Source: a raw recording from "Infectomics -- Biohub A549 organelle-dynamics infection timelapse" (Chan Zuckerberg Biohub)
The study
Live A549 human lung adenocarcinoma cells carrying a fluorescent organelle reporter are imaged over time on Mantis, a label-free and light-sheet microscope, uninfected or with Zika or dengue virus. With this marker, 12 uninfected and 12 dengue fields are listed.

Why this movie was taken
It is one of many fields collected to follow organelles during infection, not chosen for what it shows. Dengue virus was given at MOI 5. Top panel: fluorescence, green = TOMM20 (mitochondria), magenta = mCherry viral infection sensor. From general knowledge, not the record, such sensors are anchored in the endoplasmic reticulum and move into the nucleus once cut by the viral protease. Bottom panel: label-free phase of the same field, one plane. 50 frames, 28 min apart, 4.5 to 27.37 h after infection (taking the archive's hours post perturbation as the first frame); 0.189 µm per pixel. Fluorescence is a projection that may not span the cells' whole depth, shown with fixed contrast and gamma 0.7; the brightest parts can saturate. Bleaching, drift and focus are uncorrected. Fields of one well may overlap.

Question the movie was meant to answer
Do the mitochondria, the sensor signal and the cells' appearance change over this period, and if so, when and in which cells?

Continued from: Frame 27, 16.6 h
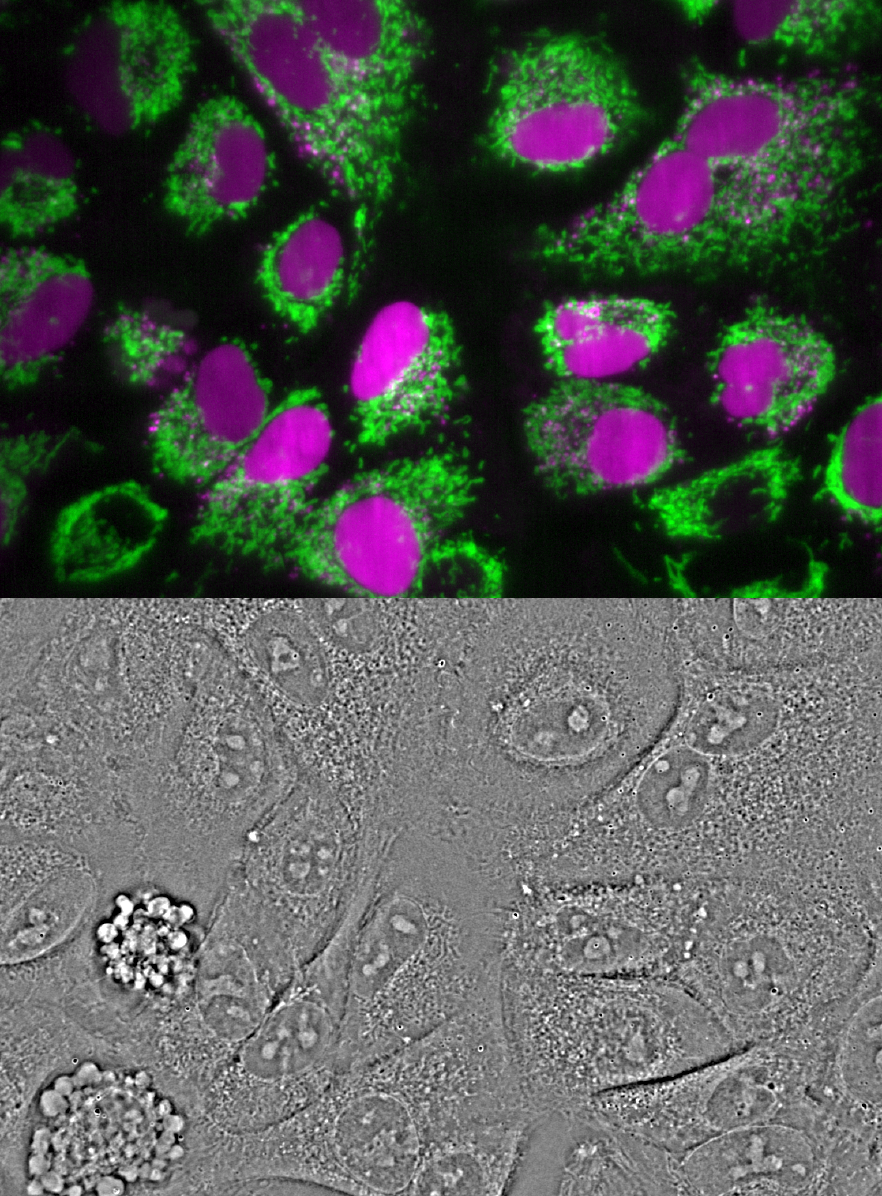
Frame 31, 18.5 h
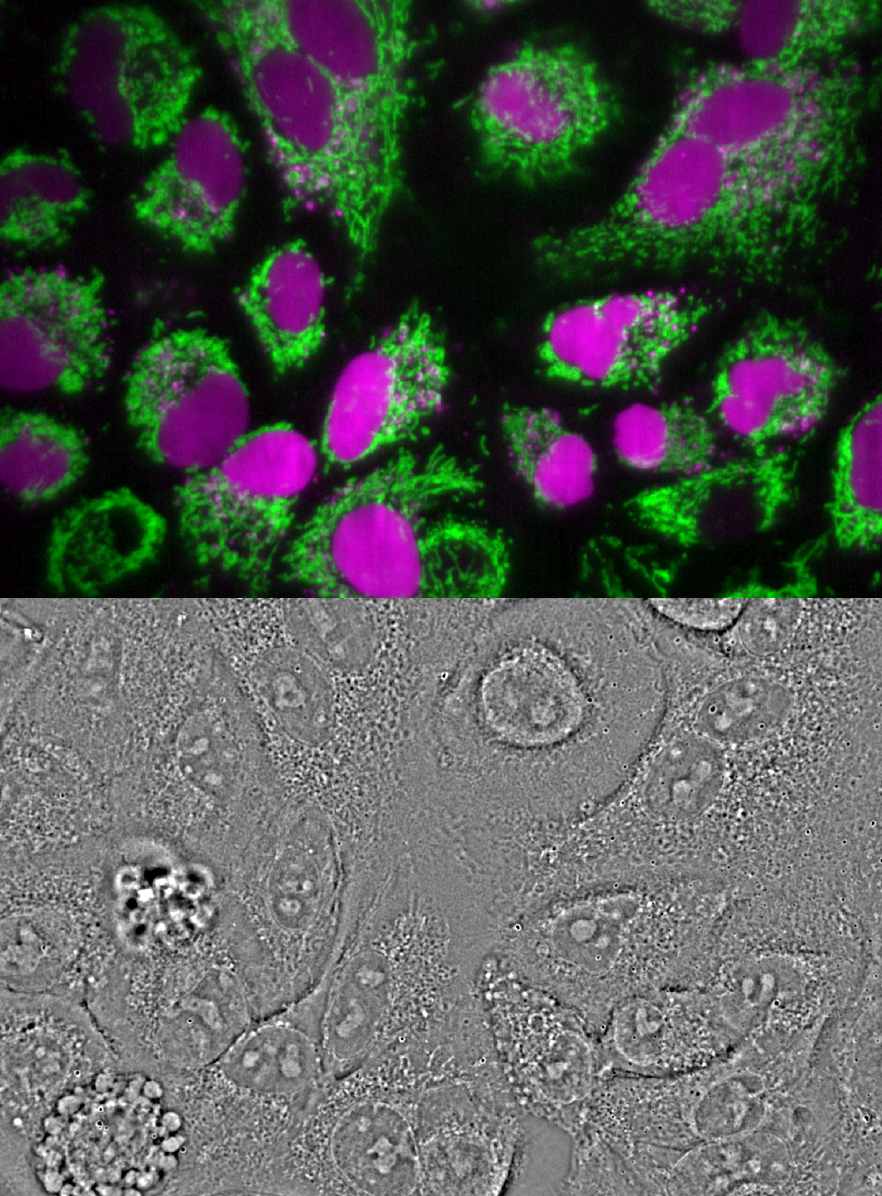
Division, not a wave of death, dominates this interval. The cell with a bright sensor-filled nucleus at lower right rounds up by 17.1 h, its nuclear signal dispersing among short mitochondrial threads, and has split by 17.6 h. A left-edge cell with moderate sensor also balls up at 17.1 h and has a re-formed nucleus by 17.6 h. Both lower-right daughters' small nuclei are bright by 18.0-18.5 h, about 1.4 times their mother's, so concentration in small nuclei adds to the signal. Set against the dimmer nuclei from the dimmer upper-left mothers, this suggests that daughters inherit their mother's sensor state, as expected for already cleaved, import-competent protein, though differing expression could do the same. Infection evidently has not blocked this cell's division.

The collapsed cell's TOMM20 and sensor are broken into faint dots by 17.6 h and almost invisible by 18.0 h. Breakdown is likely, but the body is also blurred in phase by then, so part of the loss may be the corpse lifting out of the imaged depth. The cell I flagged for similar beads survives with tubular mitochondria and largely loses them, so beads were a poor warning.

The single cell beside the upper binucleate one contracts around its nucleus from 18.0 h, mitochondria closing over it and nuclear signal dimming. This may be premitotic rounding or stress; its nucleoli persist.

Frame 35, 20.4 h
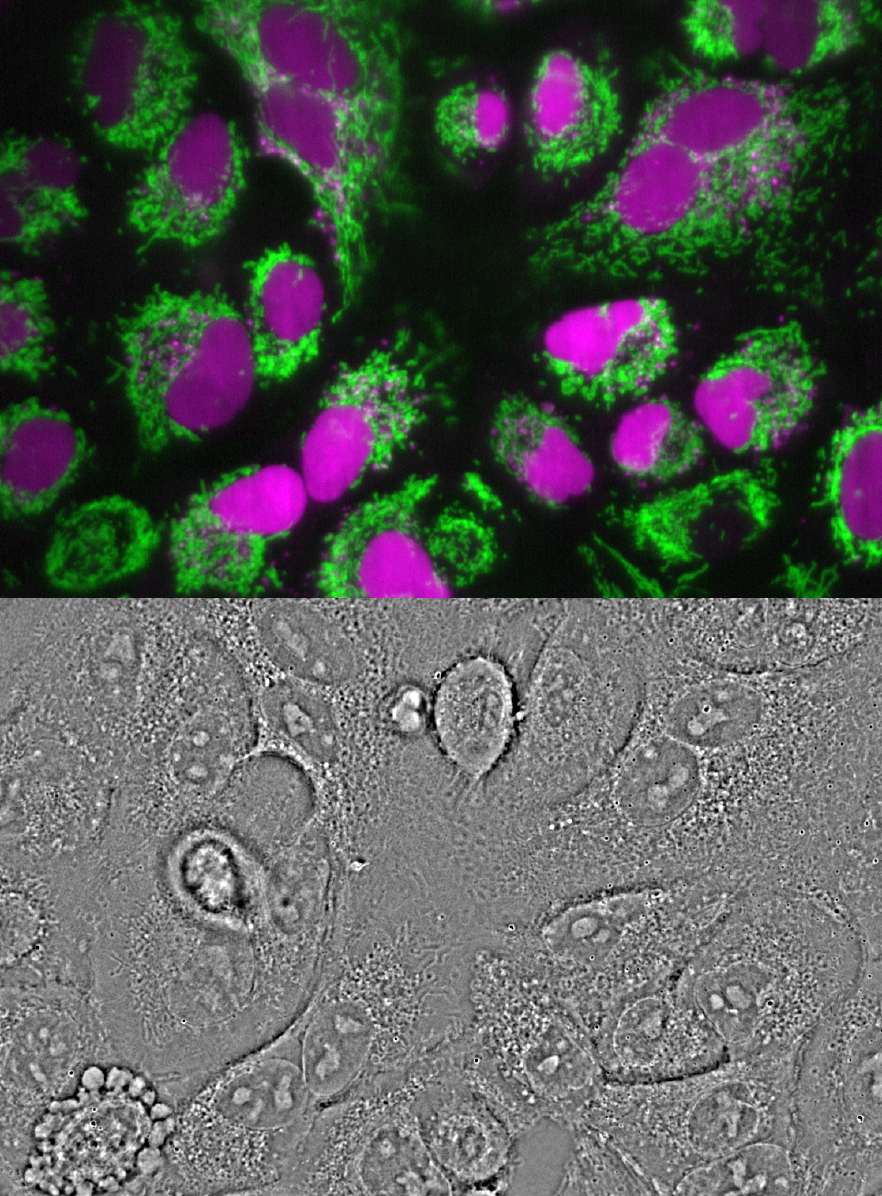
Division again dominates, and the contracted cell beside the upper binucleate one was rounding before mitosis, not stressed. Its nucleus stands clear of overlying mitochondria, sensor-filled, at 19.0 h, then loses sensor at 19.4 h as the envelope breaks down and mitochondria scatter. By 20.4 h two daughters have sensor-filled nuclei; one is already spread, the other still rounded with a small bleb. Their nuclei are about a fifth to a third brighter than their mother's was at 16.6 h, before it rounded. So the daughters do take after their mother, and packing into small nuclei adds a modest boost.

The sensor-poor cell at lower centre also divides. Its mitochondria break into dots at 19.0 h, a pair of rounded cells appears at 19.4 h, and tubules are back by 19.9 h, too reversible for lasting viral damage.

The dead cell's remnant compacts inside a smooth rim against its surviving neighbour, possibly engulfment, though one phase plane cannot exclude a body lying on top. Nondividing cells keep tubular mitochondria, and nuclear sensor stays strongest in the lower and right-hand cells.

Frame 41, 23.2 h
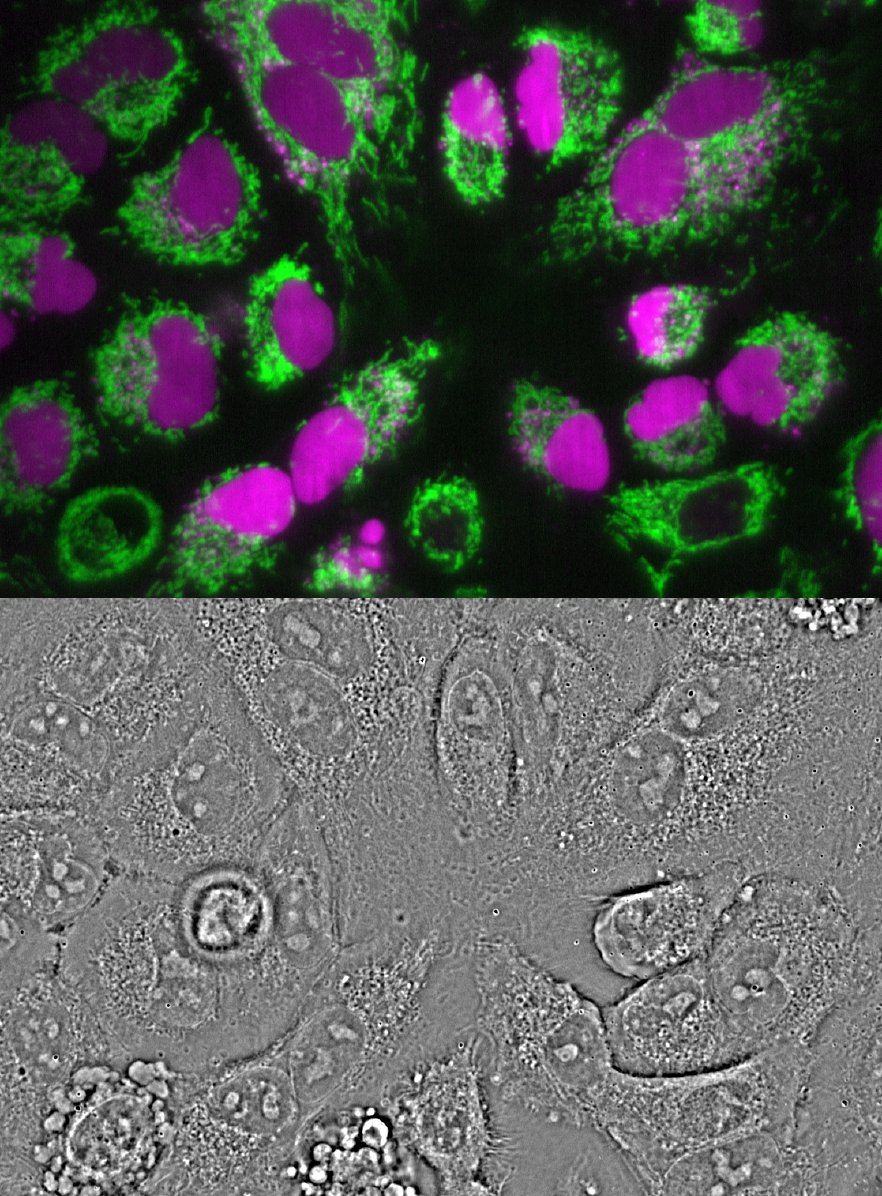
Death now reaches a cell with strong nuclear sensor. The lower-centre cell keeps tubular mitochondria and an intact nucleus through 22.2 h, but by 22.7 h it has contracted and is already blebbing heavily, its network reduced to a clump of short pieces beside a shrunken nucleus. By 23.2 h its sensor lies in several compact spheres beside clumped TOMM20. These are probably nuclear fragments, so apoptosis is likely, and the whole change from spread cell to blebbing ball takes less than 28 min. This is better circumstantial evidence for virus-linked death than the earlier collapse, though one cell cannot prove it; its sensor-poor neighbour survives. A blebbing body at the upper-right edge may be another dying cell.

The bright-nucleus cell right of the gap abruptly retracts at 23.2 h, its mitochondria packed against a smaller nucleus. The earlier contracted cell went on to divide, so this could be death or premitotic rounding.

A left-edge cell rounds at 21.8 h and daughter nuclei are visible by 22.7 h. The upper daughters flatten and their nuclei enlarge yet stay bright, so packing alone no longer explains their sensor signal; continued cleavage or accumulation is likelier. Most other cells' mitochondria remain tubular.

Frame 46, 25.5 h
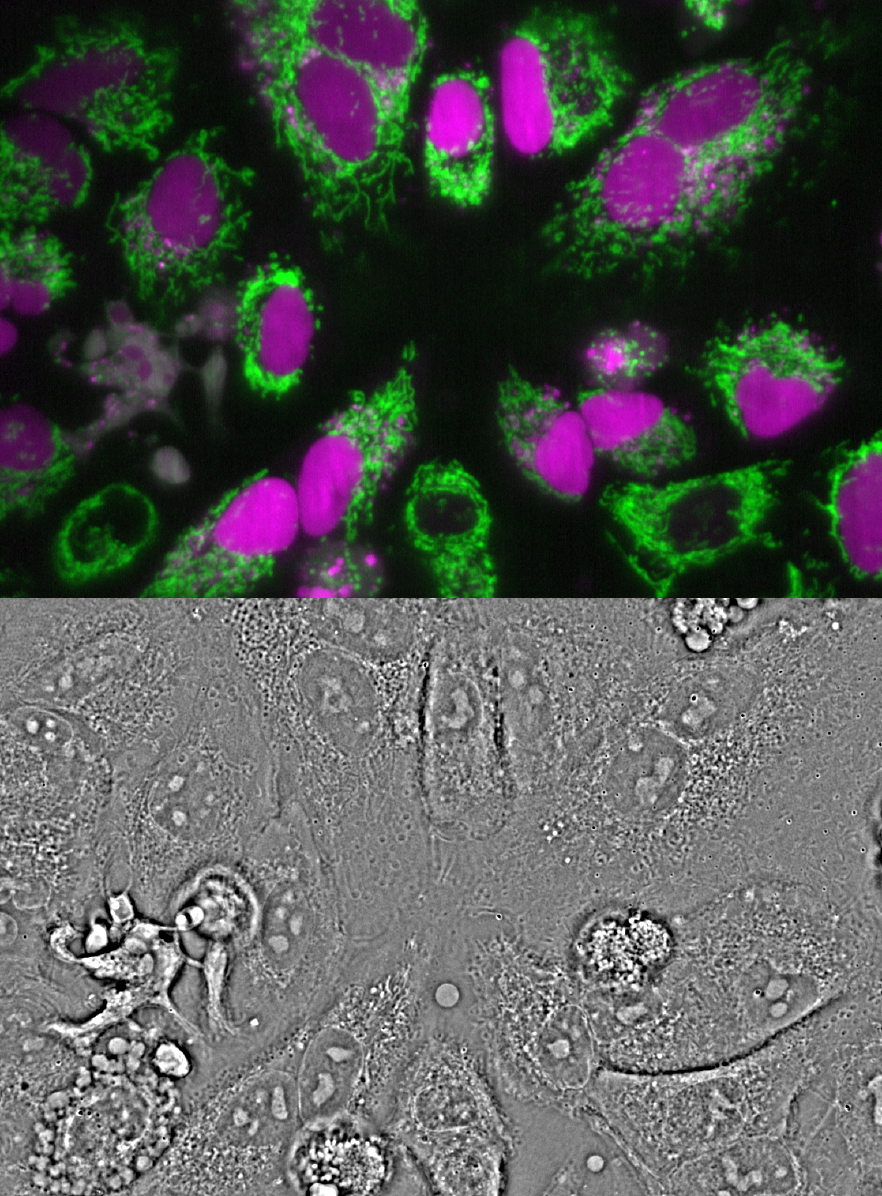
Death, not mitosis, claims the contracted cell right of the gap. By 23.6 h it blebs violently and its nuclear sensor breaks up; by 25.5 h it is a compact granular ball with dotted TOMM20 and condensed sensor clumps. The lower-centre cell likewise keeps sensor in compact spheres, so apoptosis is likely in both. No cell collapsed like this in three uninfected fields viewed over the same hours, so a viral link is more likely, though still circumstantial.

The neighbour of the earlier remnant dies differently. It looks intact with tubular mitochondria at 23.6 h, swells into balloon-like blebs at 24.1 h, throws out branched processes by 24.6 h and is a spiky husk by 25.5 h, with faint, diffuse and nearly equal signal in both channels. TOMM20 is membrane-anchored, so this even signal may be autofluorescence of dead protein rather than leaked markers. A lytic end is plausible, perhaps after rapid apoptotic disassembly. Its nuclear sensor was only moderate, so brightness alone does not predict death. Sensor becomes visible in the rimmed remnant beside it at 24.1 h, leaving engulfment unresolved.

Most survivors keep tubular mitochondria, although the upper-middle cell bordering the gap withdraws its mitochondria-filled process. Two small daughter cells now carry mostly short pieces or dots without dying, so fragmentation does not by itself announce death. The older blebbing cell retains its ring.

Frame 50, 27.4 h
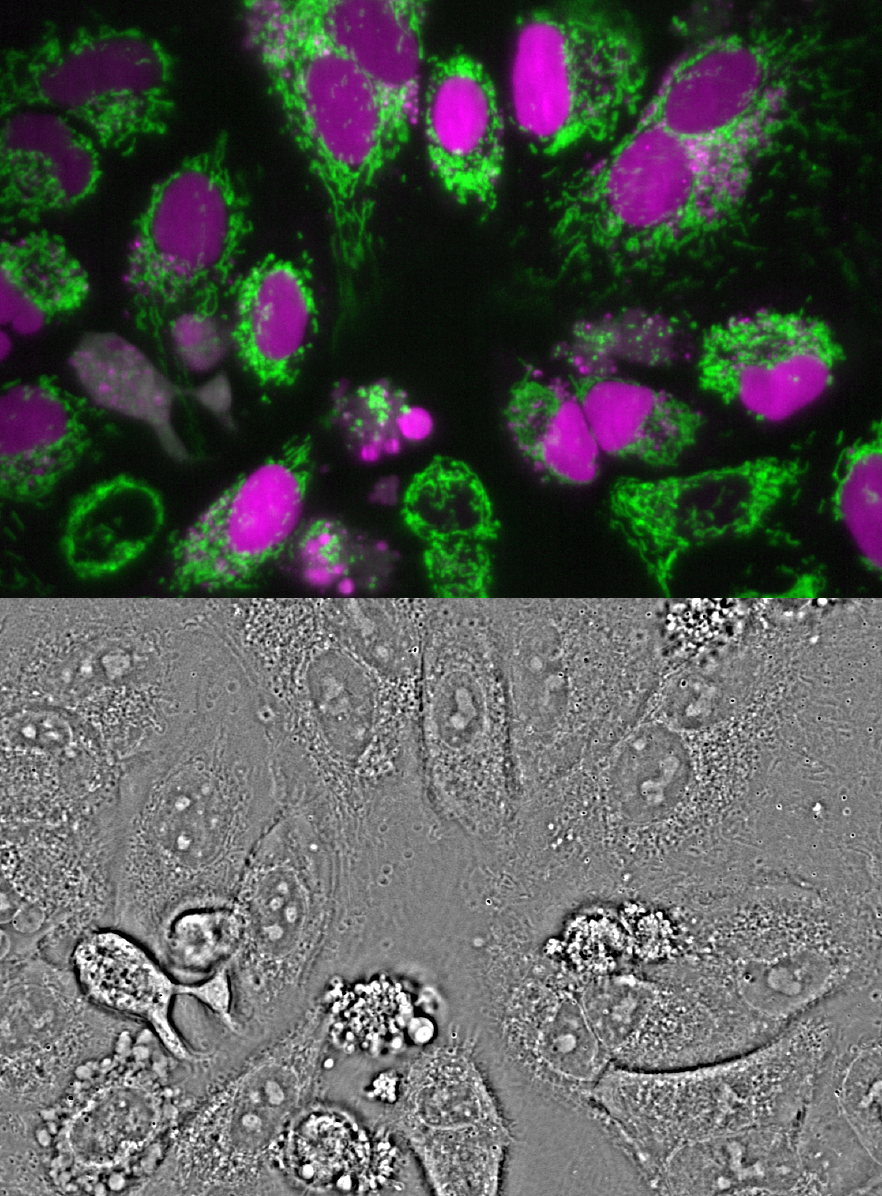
A third cell with strong nuclear sensor dies, again probably by apoptosis. The right-hand member of the lower bright-nucleus pair still has tubular mitochondria at 26.0 h. By 26.4 h it has contracted against its partner and begun to bleb, its nucleus shrunken and mitochondria stranded in a trailing retraction fibre; by 26.9 h it is a blebbing ball with dotted TOMM20 and sensor in smooth spheres. The network thus breaks up with the collapse, not visibly before it. Its bright partner and sensor-poor neighbour survive. Uninfected fields reach this age without such collapses, so infection is the likely setting for these deaths, but sensor brightness does not say which cell will die.

The dead cell right of the gap spreads into loose fragments and loses its condensed sensor, probably through secondary lysis. The branched husk rounds into a smooth, tailed body still diffusely labelled, perhaps passive recoil as its attachments fail.

The upper cell bordering the gap extends aligned mitochondrial tubules into a narrow process from 26.4 h, so its earlier withdrawal was reversible. Most survivors keep threads and tubules, but two small daughters hold mainly short pieces or dots. Uninfected cells at this age look at least as dotted, so this is not evidence of viral fragmentation. The older blebbing cell keeps its ring.

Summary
These A549 cells keep migrating and dividing through the first day of dengue exposure while the infection sensor builds up in their nuclei. At 4.5 h the sensor is mostly cytoplasmic puncta over dim nuclei. A few nuclei brighten by 9.6 h, many by 14.3 h, and nearly all sensor-expressing cells by 20.4 h. Sensor-filled, mitochondria-free area grows from about 2% of cell area at 4.5 h to 4% at 8.2 h, 9% at 9.6 h, 20% at 14.3 h and 23% at the end. It stays within about 5-11% in three uninfected fields, where nuclei remain dimmer than cytoplasm. This fits NS2B3 cleavage followed by nuclear import; a similar reporter entered nuclei from about 8 h of dengue infection and not in mock cells [PMC9640912].

TOMM20-labelled mitochondria remain threads and tubules in most nondividing survivors, and shift within cells as they move or extend processes. They break into short pieces at mitosis (8.2, 14.3, 14.8, 17.1, 19.0 h) and regain tubules within about an hour or two, as expected of mitotic fission. Sensor leaves the nucleus when the envelope breaks down and re-enters in the daughters.

Death begins with one collapse at 16.6 h and becomes commoner from 22.7 h. Three bright-nucleus cells bleb and die, probably by apoptosis, with blebbing first seen at 22.7, 23.6 and 26.4 h; another cell collapses at 24.1 h.

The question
Largely answered. Nuclear sensor clearly rises, earliest in the bridging cell (from 5-8 h) and first daughters (compare 4.5, 9.6 and 14.3 h) and later in the binucleate and left-hand cells (14.3-20.4 h). The flat uninfected fields, all from one well, make reporter build-up or repeated division poor explanations. Sensor-poor cells cannot report infection. Mitochondria show no general dengue-linked fragmentation: a few small survivors become dotted by 24-27 h, but uninfected cells look at least as dotted then. In the dying cells the network breaks up with the collapse, not visibly before it at 28 min sampling (22.2-22.7, 26.0-26.4 h). Cell appearance changes mainly through division, then death (16.6, 22.7-27.4 h). No collapse was seen in the uninfected fields and the same dengue well shows more, so infection is the likely cause, but a few fields cannot settle it, and some bright cells survive while a moderate one dies.

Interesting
1. The granular lower-left cell blebs at 5.4 h and then from 6.8 h to the end, yet keeps a network of tubular mitochondria. This could be sustained actomyosin-driven blebbing without commitment to death. The persistence is clear; the cause is a guess. Test with an annexin V/caspase reporter, membrane potential dye and ROCK inhibition.

2. Daughters take after their mothers in nuclear sensor: bright mothers (dividing at 17.1 and 19.4 h) give bright daughters and dimmer ones (8.2, 14.8 h) dimmer daughters at the same age, each pair at about 1.2 to 2.5 times its mother's level. Inherited cleaved sensor plus small-nucleus packing would explain this. The first pair then doubles again, which points to continuing cleavage. Moderate confidence. Track lineages in protease-inhibited cells, then stain for NS3.

3. Deaths look different: some leave condensed sensor spheres, whereas the 24.1 h collapse leaves a branched husk with even signal in both channels, possibly autofluorescence. Apoptosis and a more lytic death may coexist. The morphologies are clear, the pathways uncertain. Test with faster imaging, caspase-3 and membrane-integrity dyes, and caspase or necroptosis inhibitors.

